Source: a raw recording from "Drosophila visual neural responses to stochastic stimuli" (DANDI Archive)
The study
The authors change ion channel expression in single cell types of the fruit fly motion-detection circuit and ask how the timing of excitatory and inhibitory inputs affects the speed tuning of motion detection. CT1 is an inhibitory amacrine cell that provides input to the direction-selective T4 cells.

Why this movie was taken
It is one of many recordings made to measure how cell types in this circuit respond to visual stimuli. This is a control female with no manipulation listed. CT1 in the optic lobe of a living fly expresses GCaMP6f (brighter when calcium rises), imaged by two-photon microscopy at 930 nm. One grey panel shows fluorescence. There are 195 frames over 59.69 s, about 0.31 s apart, each averaging 4 raw frames, so faster changes are blurred; times assume the stated 13 Hz, although a series header says 3 Hz. Stimulus content and timing during the clip are not stored, and scale is not recorded. Stored frames appear motion-corrected; 129 raw frames shifted by over 8 px were moved back, so black margins and jumps can come from processing. Stripes or uniform flicker are probably stray stimulus light. Contrast is fixed; the view may be rotated or mirrored.

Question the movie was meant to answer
Does calcium in CT1 change during the visual session and, if so, where and when?

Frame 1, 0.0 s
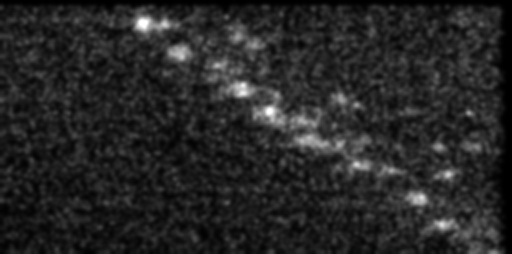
CT1 is a GABA-releasing amacrine cell. Other work shows that a single CT1 spans each optic lobe, putting a small terminal in nearly every retinotopic column of medulla layer M10, where it inhibits T4, and of lobula layer Lo1, where it contacts T5. Very thin neurites join the terminals, so each can behave as a nearly independent compartment that follows its own column's input: brightening in M10, largely through Mi1, and darkening in Lo1. In T4, this delayed inhibition shapes direction selectivity along with excitation, so its timing should affect speed tuning. This unmanipulated female gives a reference for how CT1 calcium follows the stimulus.

Here CT1 appears as an oblique chain of separate GCaMP6f-bright swellings, as expected for one terminal per column in a layer cut edge-on, probably M10 given the study's focus on T4, though Lo1 can't be excluded. Weaker puncta flanking one side are probably terminals or neurites partly out of focus. The swellings differ in brightness, and in the close-up one has a compact bright core, but a single frame can't separate higher calcium from more indicator or better focus. The terminals hold enough calcium-bound or baseline indicator to be seen; whether any is responding must come from later changes.

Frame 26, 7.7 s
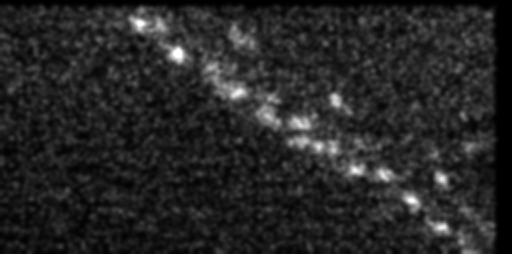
CT1's terminals brighten together once in these eight seconds, probably because calcium rises briefly in many of them at once. The signal summed along the chain jumps to about 20% above its usual level at 5.2 s, peaks near 40% above at 5.5 s and has fallen below that level by 6.5 s. Nearly every terminal takes part, most strongly around mid-chain, and the row keeps its order and its gaps. The signal stays about 8% low until 7.1 s and has recovered by 7.7 s, so nothing lasting follows.

Input reaching many columns together, as full-field brightening would give in M10, could load all these compartments at once, and a fall within about a second suits GCaMP6f once calcium is cleared. Sideways movement only spreads a terminal's light; it cannot add this much to the total, and the terminals are no more compact than usual, as they should be if focus alone had improved. The background and the puncta flanking the upper chain stay level, which argues against stray light or a laser change. A brief shift of the layer through the focal plane can't be fully excluded. Without stimulus timing, and with one event, this is a probable calcium transient, not a demonstrated visual response.

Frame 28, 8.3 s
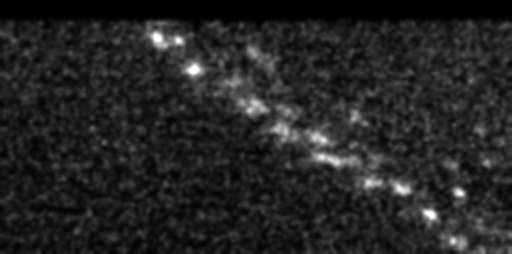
CT1 shows no clear calcium response over this 0.6 s. The terminals at the two ends of the chain stay bright, and the mid-chain terminals change mainly in outline, so the partial recovery seen at 7.7 s neither grows into a shared rise nor clearly collapses. The whole row jumps between 8.0 and 8.3 s with its spacing intact and by about the same amount as the black margins, so the jump is mostly the alignment step, not movement of CT1 or its layer.

Two smaller differences remain. The punctum beside mid-chain fades by 8.0 s and stays weak, while the pair at the chain's upper end separates into two compact spots by 8.3 s. Independent compartments could let calcium fall in one terminal without its neighbours, but these changes are no larger than earlier flicker. Slight focus drift and few photons per frame are probably enough to explain them.

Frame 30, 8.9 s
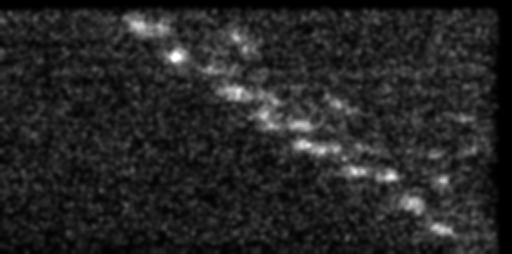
CT1's terminals blur here with no clear calcium response. At 8.6 s the separate terminals smear into a dim, nearly continuous band, yet the light summed along the chain stays within about 2% of its usual level. By 8.9 s they have re-formed in the same order and with similar spacing, and the bright terminal near the upper end is again compact. A fall in calcium would dim each terminal in place and lower the total. It would not erase the gaps between neighbours, so the four averaged raw frames probably caught the layer at different positions, through brain movement, imperfect alignment or both. Muscle activity in the living fly could cause such movement, but the fly's behaviour is not visible.

The recovery is incomplete: the upper pair and the lower-end terminals are softer than at 8.3 s. A residual focus shift explains that better than shared input to all columns. This episode differs from the brightening near 5.5 s, when the total itself rose and the terminals stayed separate.

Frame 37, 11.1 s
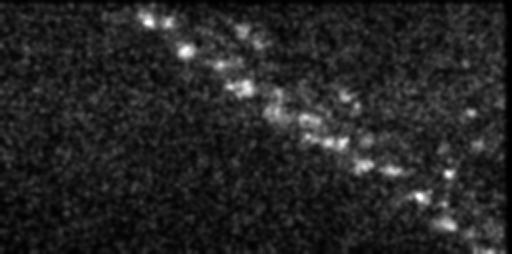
CT1 shows no lasting calcium change over these two seconds, and its terminals keep the same order along the layer. By 9.2 s the upper pair and the second-to-last terminal at the lower end are compact again, so the softness at 8.9 s was brief, as expected if tissue movement had just ended.

The mid-chain terminals still flicker: they soften at 9.5 s, sharpen at 9.8 s and are diffuse again at 10.5 s. Within one elongated mid-chain cluster, the brightest part is at the upper end at 9.8 s but toward the lower end by 11.1 s. Separate compartments following neighbouring columns could produce such a switch. However, outlines change along with brightness, and the punctum beside mid-chain also blurs at 9.5 and 10.5 s before sharpening at 11.1 s. Small focus changes and photon noise therefore probably explain most of it. Any visual response here is too small or too fast to separate from that flicker.

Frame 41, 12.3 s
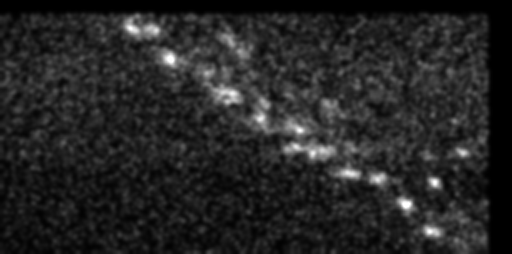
CT1 shows no clear calcium response here. Through 11.7 s its terminals stay in place and only flicker: the bright terminal below the upper pair stays strong, while mid-chain clusters change outline. At 12.0 s nearly all dim and spread together, then by 12.3 s they are distinct again in the same order. A calcium fall would dim each terminal in place, but that bright terminal is drawn out across the layer, in the direction the row jumps.

The row and the black margins shift by similar amounts, so averaging raw frames given different alignment offsets probably caused much of the smear, as at 8.6 s.

The two lowest clear terminals, and the punctum beside them, are compact and bright at 12.3 s. Local input to those columns could do this, but sharper focus or steadier averaging is at least as likely, and one frame cannot show a sustained rise.

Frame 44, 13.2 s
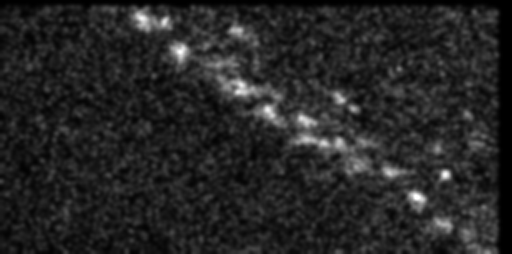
CT1 shows no sustained calcium change over this 0.9 s. Its terminals dim and broaden together at 12.9 s, and most are distinct again by 13.2 s, including the bright one below the upper pair. This resembles the smear at 12.0 s and again accompanies a jump of the row and margins, so unsteady averaging probably contributes. However, the punctum beside the lower end stays fairly compact at 12.9 s, whereas a uniform sideways smear should blur it as much as its neighbours. A slight focus shift that affects the chain more than this punctum could explain the difference. The light summed along the chain does not drop, so a shared calcium fall is unlikely.

The lowest clear terminal stays bright at 12.6 s, then remains soft at 13.2 s, while its neighbour up the chain recovers. The brightness of that pair at 12.3 s therefore was not the start of a sustained shared rise. CT1's compartments could diverge like this, but the lowest terminal's changing outline makes focus a likelier cause.

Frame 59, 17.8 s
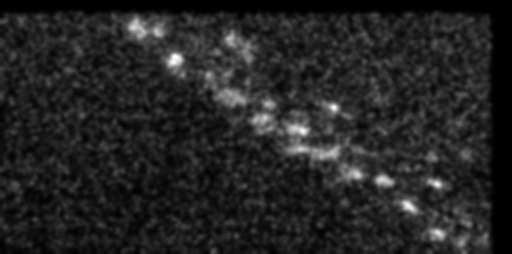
CT1's terminals hold a small shared lift midway through these 4.6 s, but no sustained change. From 14.5 to 16.3 s the light summed along the chain averages about 8% above its usual level, far less than at 5.5 s, and has faded by 17.2 s. Weak input to many columns could do this. The terminals are also at their sharpest in these frames, so steadier focus is about equally likely. Their order is unchanged, and the lowest clear terminal, soft at 13.2 s, is compact again by 14.8 s, so that softness did not mark a lasting fall in calcium.

The dimmest moment, at 17.2 s, smears most of the chain while its total stays level, and it largely reverses by 17.8 s. A partly filled margin there shows that raw frames with different offsets were averaged, although brain movement probably made those offsets necessary.

One local difference is also modest: the upper mid-chain cluster is bright at 14.8 s and again near 16 s, then more diffuse to 17.8 s, when the punctum beside mid-chain is compact. Separate CT1 compartments could diverge as their columns receive different input. A small focal shift or tilt is probably the simpler explanation.

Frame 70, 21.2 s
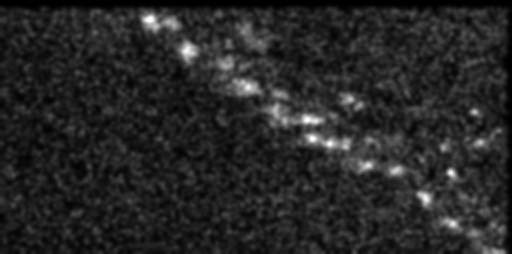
CT1 again shows no sustained calcium change, and the largest event here is probably motion. At 19.1 s the terminals merge into a dim band along the layer, while the puncta beside mid-chain and beside the lower end stretch into short streaks in nearly the same direction. A calcium fall would dim each terminal in place; a common stretch fits displacement of the whole field during averaging, from brain movement, imperfect alignment or both. The terminals are separate but soft at 19.7 s and mostly compact by 21.2 s, in the same order.

The upper mid-chain cluster, diffuse at 17.8 s, has a bright core at 18.5 s and regains it after the smear, so its longer dimming was not a lasting calcium fall. Below it, the elongated cluster resolves into about three spots by 21.2 s. These may be terminals of neighbouring columns or lobes of one terminal, so its earlier shift in brightness could partly reflect which spots were in focus.

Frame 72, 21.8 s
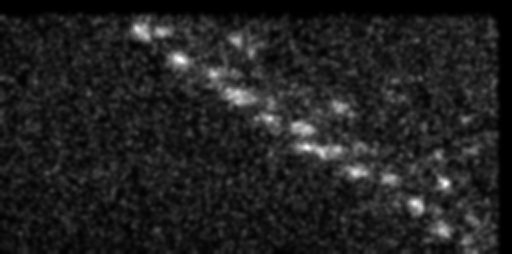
CT1 shows no clear calcium response over this 0.6 s; its terminals blur together and re-form in the same order. At 21.5 s much of the chain dims and stretches along one direction, while the punctum beside the lower end and the nearby terminal each become a pair of spots with similar spacing. Calcium changes in separate compartments would not split two structures alike, so the averaged raw frames probably held at least two different offsets. That strengthens the alignment explanation, although brain movement may have created the offsets.

By 21.8 s the bright terminal below the upper pair is compact again, but the upper mid-chain cluster has lost its bright core. The flanking puncta beside it are sharper, while those farthest from the chain are fainter. This mixed pattern could include local calcium differences, but slight refocusing is more likely. The three spots in the elongated cluster have partly merged, so they cannot yet be counted as three column terminals.

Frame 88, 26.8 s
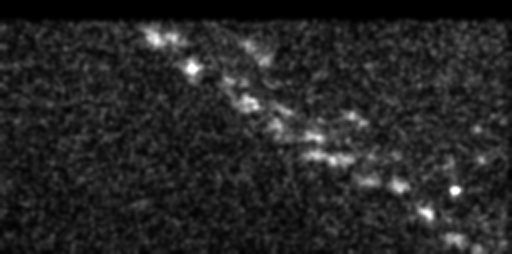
CT1 shows no shared, sustained calcium change over these five seconds. In the pair of terminals just below the elongated cluster, the upper one was brighter at 21.8 s, and the lower one stands out at 22.8, 23.4 and 26.8 s. In between, the upper one matches or exceeds it, at 24.0 to 24.6 and 25.5 s, so the pair flickers from frame to frame around a balance that now leans slightly toward the lower terminal. Separate CT1 compartments could diverge if their columns received different input, but flicker this fast comes largely from photon noise and blur. A new spot or short streak beside mid-chain also becomes clear from 23.4 s, so slight refocusing may explain the lean. That flanking structure could be another terminal or a neurite.

The terminals soften at 24.3 s and merge into a dim band at 25.8 s, yet the light summed along the chain barely changes and their order returns each time, as in earlier smears from motion or alignment. The punctum beside the lower end is very bright and compact at 26.8 s, but one frame cannot separate higher calcium from sharper focus.

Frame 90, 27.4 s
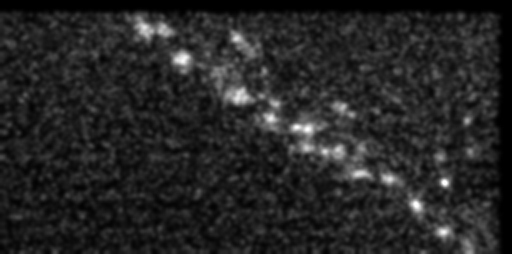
CT1 shows no clear calcium response over this 0.6 s. Its terminals merge into a dim band along the layer at 27.1 s and are separate again by 27.4 s, in the same order. The puncta flanking the chain also fade or blur at 27.1 s, so movement or mixed alignment offsets during averaging explain this better than a calcium fall in every compartment.

In the pair below the elongated cluster, the upper terminal is compact and about as bright as the lower at 27.4 s. The pair evened out across a smear, which suits flicker or refocusing better than a sustained difference in column input. The elongated cluster again resolves into about three spots, while the bright terminal below the upper pair is broader. The punctum beside the lower end remains compact and bright after the smear, but higher calcium there is still not separable from good focus.

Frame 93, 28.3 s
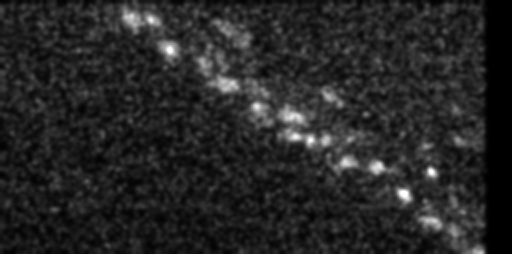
CT1 shows no shared, sustained calcium change over this 0.9 s. Its terminals soften at 27.7 s, when the punctum beside the lower end and the nearby terminals stretch in nearly the same direction, so displacement during averaging again explains the dimming better than a calcium fall. By 28.3 s most are compact in the same order, and the row has shifted with the margins.

The elongated cluster merges at 27.7 and 28.0 s, then resolves into three spots again. Their return after blurring makes stable structure more likely than chance noise, though they could still be separate column terminals or lobes of one. The pair below stays about equally bright, so its earlier imbalance has not returned.

The lowest clear terminal is diffuse at 28.0 s and still broad at 28.3 s, while its neighbour up the chain is compact and bright. Separate compartments could diverge this way, but the broadening suggests a local focus difference, as before.

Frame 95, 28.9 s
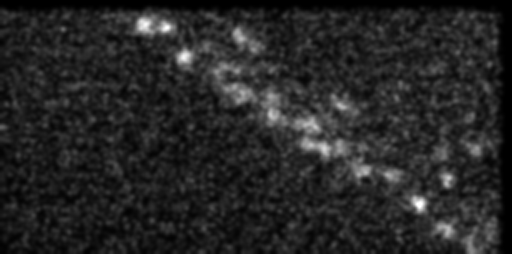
CT1 shows no shared calcium change over this 0.6 s, but its terminals recover unevenly from another smear. At 28.6 s the pair below the elongated cluster, the bright terminal near the lower end and the punctum beside it all stretch in nearly the same direction, as expected from displacement during averaging.

By 28.9 s the upper pair, the terminal below it and that lower bright terminal are compact and bright again. Mid-chain terminals stay dim and diffuse: both members of the pair below the elongated cluster have faded together, and the cluster's three spots have partly merged. A uniform sideways smear should blur the ends as well, so it cannot explain this frame alone. Calcium could have fallen in the central columns only, since CT1's compartments can act separately. However, the terminals broaden as they fade, so a tilt or bend of the layer relative to the focal plane, or movement during only part of each scan, is likelier. A calcium fall would need to persist with sharp outlines.

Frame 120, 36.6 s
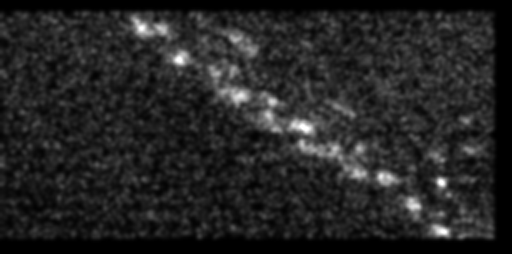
CT1 shows no shared, sustained calcium change over these eight seconds. Its central terminals are distinct again by 29.5 s, soften briefly at 30.2 s and re-form by 30.5 s, so the fading at 28.9 s lasted only about half a second. Recovery that quick suits movement or a passing tilt better than a calcium fall in the central columns.

The largest change comes at 32.9 and 33.2 s, when the whole chain merges into a dim band and then separates, in the same order, by 33.5 s. The summed light falls about 10% at first, but the gaps fill and the flanking puncta blur too, so displacement explains most of it. A small calcium dip cannot be excluded.

The clearest local candidate is the terminal just above the elongated cluster. It brightens gradually, and from 34.2 to 36.6 s it is steadily about 17% above its usual level. Continuing column input could hold calcium there, since GCaMP6f decays within about a second. Such a slow climb, in a terminal that stays well defined, fits gradual refocusing at least as well. In the pair below the cluster the lower terminal is now usually the brighter. The punctum beside mid-chain thins into a streak, which also suits shifting focus.

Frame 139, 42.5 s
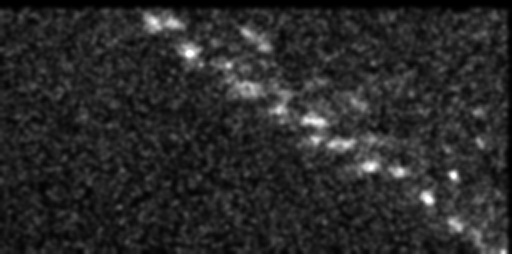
CT1 shows no shared, sustained calcium change over these six seconds. The largest event is a smear at 41.8 and 42.2 s: nearly every terminal, including the upper pair and the bright one below it, merges into a dim band, then all are distinct again in the same order at 42.5 s. The light summed along the chain dips about 8% at 41.8 s but is normal at 42.2 s while the chain is still smeared, so displacement or mixed alignment offsets explain it better than falling calcium.

The clearest local fluctuation is in the terminal between the upper mid-chain cluster and the one just above the elongated cluster. It is compact and bright at 37.5 and 39.4 s, diffuse at 40.6 and 41.5 s, then small and distinct at 42.5 s. Input confined to its column could raise calcium there, but its outline changes with its brightness, so a focus shift is likelier. The candidate just below it stays about 12% above its usual level, with a brief peak at 38.5 s.

In the pair below the elongated cluster, the lower terminal is brighter in nearly every frame until the smear, and the upper one is brighter at 42.5 s. A lean lasting seconds fits a slow tilt of the layer, though independent column responses remain possible without stimulus timing.

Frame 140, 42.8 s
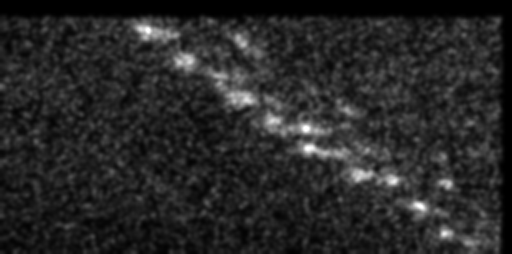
CT1 shows no shared calcium rise or fall over this 0.3 s; the terminals keep their order, and the row moves with the margins.

The clearest change is local. In the elongated cluster, the brightest part switches from the lower portion to a compact spot at the upper end, while the terminal just above it gains a bright core within a thinner, dimmer streak. Calcium could rise in these small compartments within one averaged frame if their columns received input. However, the lower portion of the cluster fades, and elsewhere the upper pair draws out into a similar streak and the punctum beside the lower end broadens. Displacement or a slight tilt during averaging is therefore likelier, with photon noise contributing.

The pair below the cluster is now nearly even, so the upper terminal's advantage at 42.5 s was brief. The new bright spots would need to persist, with stable outlines, to support a response.

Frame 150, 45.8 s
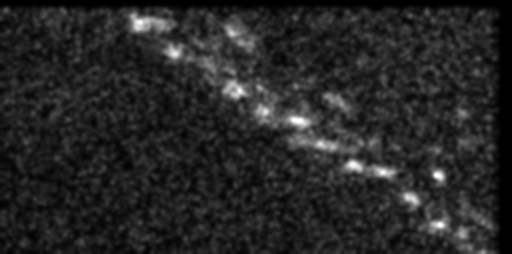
CT1 shows no shared, sustained calcium change over these three seconds, but one small compartment may. In the elongated cluster, the upper-end spot flickers from frame to frame yet averages nearly 30% above its usual level from 42.8 to 44.3 s, while the other two spots in the cluster do not rise. It is back to normal by 44.6 s, and by 45.8 s the middle is brightest. Repeated input to its column could do this. The rise barely exceeds what chance flicker gives among so many terminals, and the outlines shift too, so it is only a candidate.

The terminal just above stays bright before and after a smear, but changes from one core to two at 43.7 s and to a single elongated spot by 45.8 s. Repeated input to its column could keep calcium high there. A well-focused, indicator-rich terminal is likelier, since it was also bright at 34–37 s and its outline is unstable.

At 44.9 s the upper and central terminals merge into a dim band, while the lower-end terminals and nearby punctum remain recognisable. The summed light stays level, and partly filled margins point to mixed alignment offsets; the uneven blur suggests tilt or movement during part of each scan as well.

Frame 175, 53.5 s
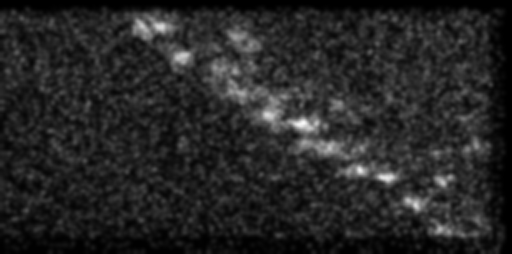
CT1 shows no shared, sustained calcium change over these eight seconds. Its terminals merge into a soft band at 49.8 s, when the punctum beside the lower end splits in two, as expected from mixed offsets during averaging, and again at 52.6 s. Each time the summed light is unchanged, and the terminals re-form in the same order.

The terminal just above the elongated cluster stays among the brightest throughout, about 11% above its usual level. Brightness this steady fits a well-focused, indicator-rich terminal better than a transient response, although steadily raised calcium can't be excluded. The pair below the cluster starts with the upper terminal strong, but the lower one then leads in most frames, most clearly at 52.3 s, before they are nearly even at 53.5 s. A lean with flicker on top fits slow tilt and noise better than alternating column responses.

The lowest clear terminal is diffuse from 48.3 to 52.3 s and about 15% dimmer than before, while its neighbour up the chain is mostly compact. Its column could have lost input, but the broadening suggests local defocus. At 53.5 s it is drawn out beside a new margin, so its recovery can't be judged.

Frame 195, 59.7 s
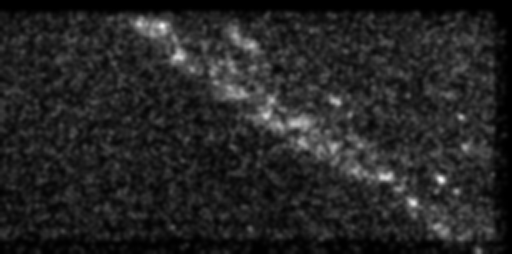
CT1 shows no calcium change here that can be separated from movement or focus. Its terminals are compact and bright at 55.7 s, merge into a dim band from 56.0 to 57.8 s, sharpen at 58.8 s and soften again by 59.7 s. The light summed along the chain dips about 10% from 56.3 to 56.9 s, yet is normal at 57.2 to 57.8 s while the band is still smeared, so displacement or defocus explains most of the dimming. A weak shared dip in calcium can't be excluded. At 59.7 s the puncta beside mid-chain and the lower end stay compact while the chain softens, so uniform smearing is not enough and a focus shift probably contributes.

The lowest clear terminal is distinct at 54.5 s, but on average it stays about 17% dim. The upper terminals and the elongated cluster's upper spot fade as well, while the terminal above that cluster and the upper flanking puncta stay relatively bright. Opposite drifts like these suit a slow tilt better than calcium loss. The terminal above the cluster dims only in the last frame.

Over the minute, the brightening near 5.5 s remains the only large shared rise. Smaller or faster column responses could still be present; finding them needs each terminal's signal averaged over stimulus repeats.

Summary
CT1 is a GABA-releasing amacrine cell. Other work shows that it places a terminal in each M10 column and also spreads through Lo1 (PMC5435463), with strong compartments that let each terminal follow its own column's input (PMC8371135). In M10 it contacts the base of T4 dendrites, where its inhibition can help shape direction selectivity.

Here CT1's terminals form an oblique chain, probably M10 cut edge-on, with weaker puncta along one side. They keep their order for 59.7 s. The main event is one shared brightening: from 5.2 s the chain's summed signal rises, peaks nearly 40% above its usual level at 5.5 s and is over by 6.5 s. Repeated dimming, for example at 8.6, 19.1, 32.9, 41.8–42.2, 44.9 and 56–58 s, is different. The gaps between terminals fill while the summed signal changes little, usually by less than 5% and at most about 12%, so movement, defocus or mixed alignment offsets explain most of it. Some terminals also drift slowly in opposite directions, notably the one above the elongated cluster, which brightens until about 34 s while the upper end fades; slow tilt is the likeliest cause.

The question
Yes, probably once. Nearly all the chain's terminals brighten together at 5.2–6.2 s, without narrowing and without a change in background or in the upper flanking puncta, as expected if calcium rose briefly in many columns. No other frame rises more than about 13%. Smaller lifts of 6–8% near 15 and 25 s coincide with sharper focus and can't be counted as responses. In another control recording of CT1, the whole chain swings up by about a quarter every ten seconds; here any ten-second rhythm is only about 2%. The movie shows no sustained shared change, and it doesn't demonstrate column-by-column responses: the best local candidate, the upper spot of the elongated cluster at 42.8–44.3 s, barely exceeds chance flicker. Without stimulus times, I can't assign any change to a visual response.

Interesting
1. The shared rise near 5.5 s does not recur at that size. It could be a response to a rare wide-field stimulus, or a spontaneous or movement-linked change; a brief focus shift is less likely. Confidence in a real calcium rise is moderate. Stimulus times and a calcium-insensitive fluorophore would test it: focus should change both signals, calcium only GCaMP6f.

2. Puncta flank one side of the chain throughout, and averaging the aligned frames shows faint, thin processes leading to some of them. They are probably neurites and terminals at a slightly different depth. I am confident they are real structures, less so of their identity. A z-stack with a membrane marker would tell.

3. The elongated cluster consistently contains about three spots, clearest at 21.2, 27.4 and 28.3 s and in the average of the whole clip. These could be terminals of neighbouring columns or lobes of one, and the upper spot's rise near 43 s without its neighbours hints that they may be separate. Confidence in the substructure is high, in separate columns low. A column marker, such as labelled Mi1, and small flashed spots could decide.

